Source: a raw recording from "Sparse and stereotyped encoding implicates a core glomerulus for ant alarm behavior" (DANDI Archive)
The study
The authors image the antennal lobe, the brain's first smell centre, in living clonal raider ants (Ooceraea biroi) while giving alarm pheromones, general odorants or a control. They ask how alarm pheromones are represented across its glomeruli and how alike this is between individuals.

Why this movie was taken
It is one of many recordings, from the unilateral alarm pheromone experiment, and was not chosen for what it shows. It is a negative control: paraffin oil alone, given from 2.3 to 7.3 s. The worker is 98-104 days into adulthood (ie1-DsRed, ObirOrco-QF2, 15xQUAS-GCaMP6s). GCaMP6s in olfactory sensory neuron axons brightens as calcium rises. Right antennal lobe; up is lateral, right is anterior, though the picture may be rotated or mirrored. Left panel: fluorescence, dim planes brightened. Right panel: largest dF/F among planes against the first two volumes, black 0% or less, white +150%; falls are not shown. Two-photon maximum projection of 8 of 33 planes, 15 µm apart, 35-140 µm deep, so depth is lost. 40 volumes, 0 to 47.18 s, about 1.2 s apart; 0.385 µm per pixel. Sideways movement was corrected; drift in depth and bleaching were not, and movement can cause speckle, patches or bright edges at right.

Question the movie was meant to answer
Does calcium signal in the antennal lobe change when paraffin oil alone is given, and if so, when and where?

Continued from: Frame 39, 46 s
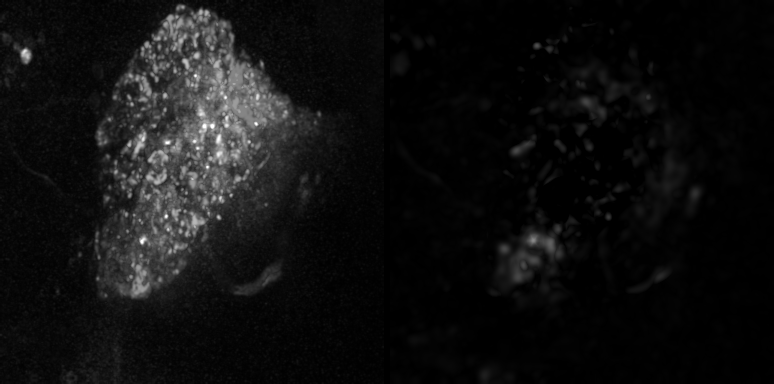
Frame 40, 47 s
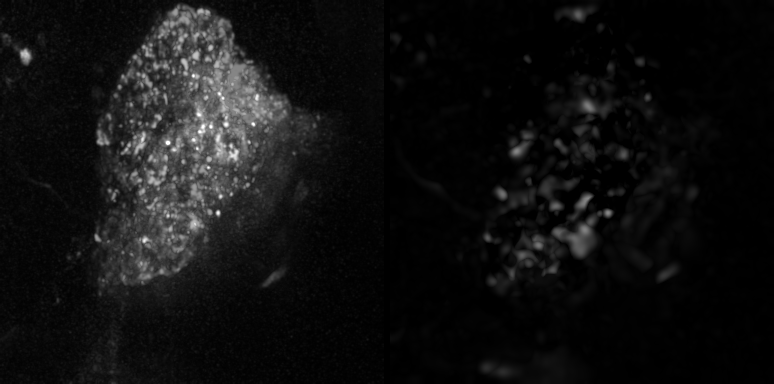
The lobe has probably left its near-baseline depth once more, so the recording ends on displacement and not on a response in the sensory axons. Within one volume the ring-like profile blurs, the medial tip dims, the medial-anterior margin rounds out and the outside strand shrinks to a stub, in a pose close to those at 6 and 42 s. A dF/F patch appears on that bulging margin, where axons have moved into space that was dim at baseline. Patches also appear at the lateral apex and beyond the medial tip, outside the lobe.

The medial haze breaks into small fragments as the texture there changes. That weakens the 46 s suggestion of spontaneous calcium entry, because clearing calcium should dim the same axons in place.

Across the movie, no glomerulus showed a convincing rise tied to the oil, and the displacements continued about 40 s after delivery ended, at much the same pace as during it. Paraffin oil alone therefore evoked no clear axonal response, although small or brief ones could be hidden by the movement.

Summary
In the ant's antennal lobe, axons of olfactory sensory neurons end in glomeruli. Odorant binding normally opens receptor channels, spikes follow, and calcium enters the terminals, which GCaMP6s would report as a rise in place. Here paraffin oil alone was delivered from 2.3 to 7.3 s.

The lobe changed little at 0-1 s. Its axon texture was partly replaced at 2 s, mostly returned by 4 s, and was displaced further from 6 to 8 s. At 10 s the central and posterior parts had returned but the medial part had not. Similar excursions continued to the last volume and were about as large after delivery as during it. The anatomy was nearest its start at 4, 12-13, 17-19, 23 and 44 s. Across volumes, dF/F rose closely with the loss of the starting texture (correlation about 0.9), so brain displacement, probably with tilt or deformation, explains most of it better than sensory firing. The strongest widespread signal, at 35 s, came long after delivery, when the lobe was most displaced.

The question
Partly answered. I saw no convincing calcium change caused by paraffin oil. The rises at 2 and 6-8 s fell during delivery or just after it, but axon texture changed with them. The patch beside the central cluster had nearly gone by 10 s and recurred without oil at 15-16, 24, 27-28, 31 and 34-39 s. Whenever the anatomy was nearest its start, no glomerulus held a strong rise. In a recording of the same worker given 6-methyl-5-hepten-2-one, by contrast, a patch near the central cluster stayed strong at 30 s, when the lobe was close to its starting anatomy and the rest of the map was nearly empty, so a lasting response can be seen through such movement. This argues against a large, lasting response to the oil. It cannot exclude a small or brief one, because movement overlapped the stimulus, falls are hidden, fluorescence drifted down by about a tenth, probably through bleaching, and the projection merges depths. One trial also cannot separate oil from delivery or spontaneous effects. In this laboratory's described method total airflow is constant (PMC11265976), but honeybee glomeruli do respond to clean air pulses (PMC8691435).

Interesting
1. The lobe repeatedly left and revisited similar positions, as at 4 and 29 s or 6 and 47 s. Muscle contraction, gut movement or haemolymph pressure might drive this. I am fairly sure of the movement, but its cause is a guess. Filming the body or recording muscle activity during imaging, with and without the valve switch, would test it.

2. The bright structure posterior to the lobe shifted partly independently, by about 5 µm at 25 s and 2 µm at 33 s, while the lateral apex hardly moved. The tissue may deform where nerves or tracheae tether it, but a single misaligned optical plane could look alike. Confidence is low to moderate, and the structure is unidentified. Inspecting the separate planes, a calcium-independent label and non-rigid three-dimensional registration would test this.

3. A haze lateral to the central cluster kept its core from 36 to 39 s, then vanished at 40 s as the local texture returned toward its starting form. It also came with earlier displacements, so smooth neuropil entering the scan is the likelier cause, and confidence in spontaneous activity is low. Recording in a stabilised brain with a calcium-independent reference, then silencing or removing the antenna, would separate these.

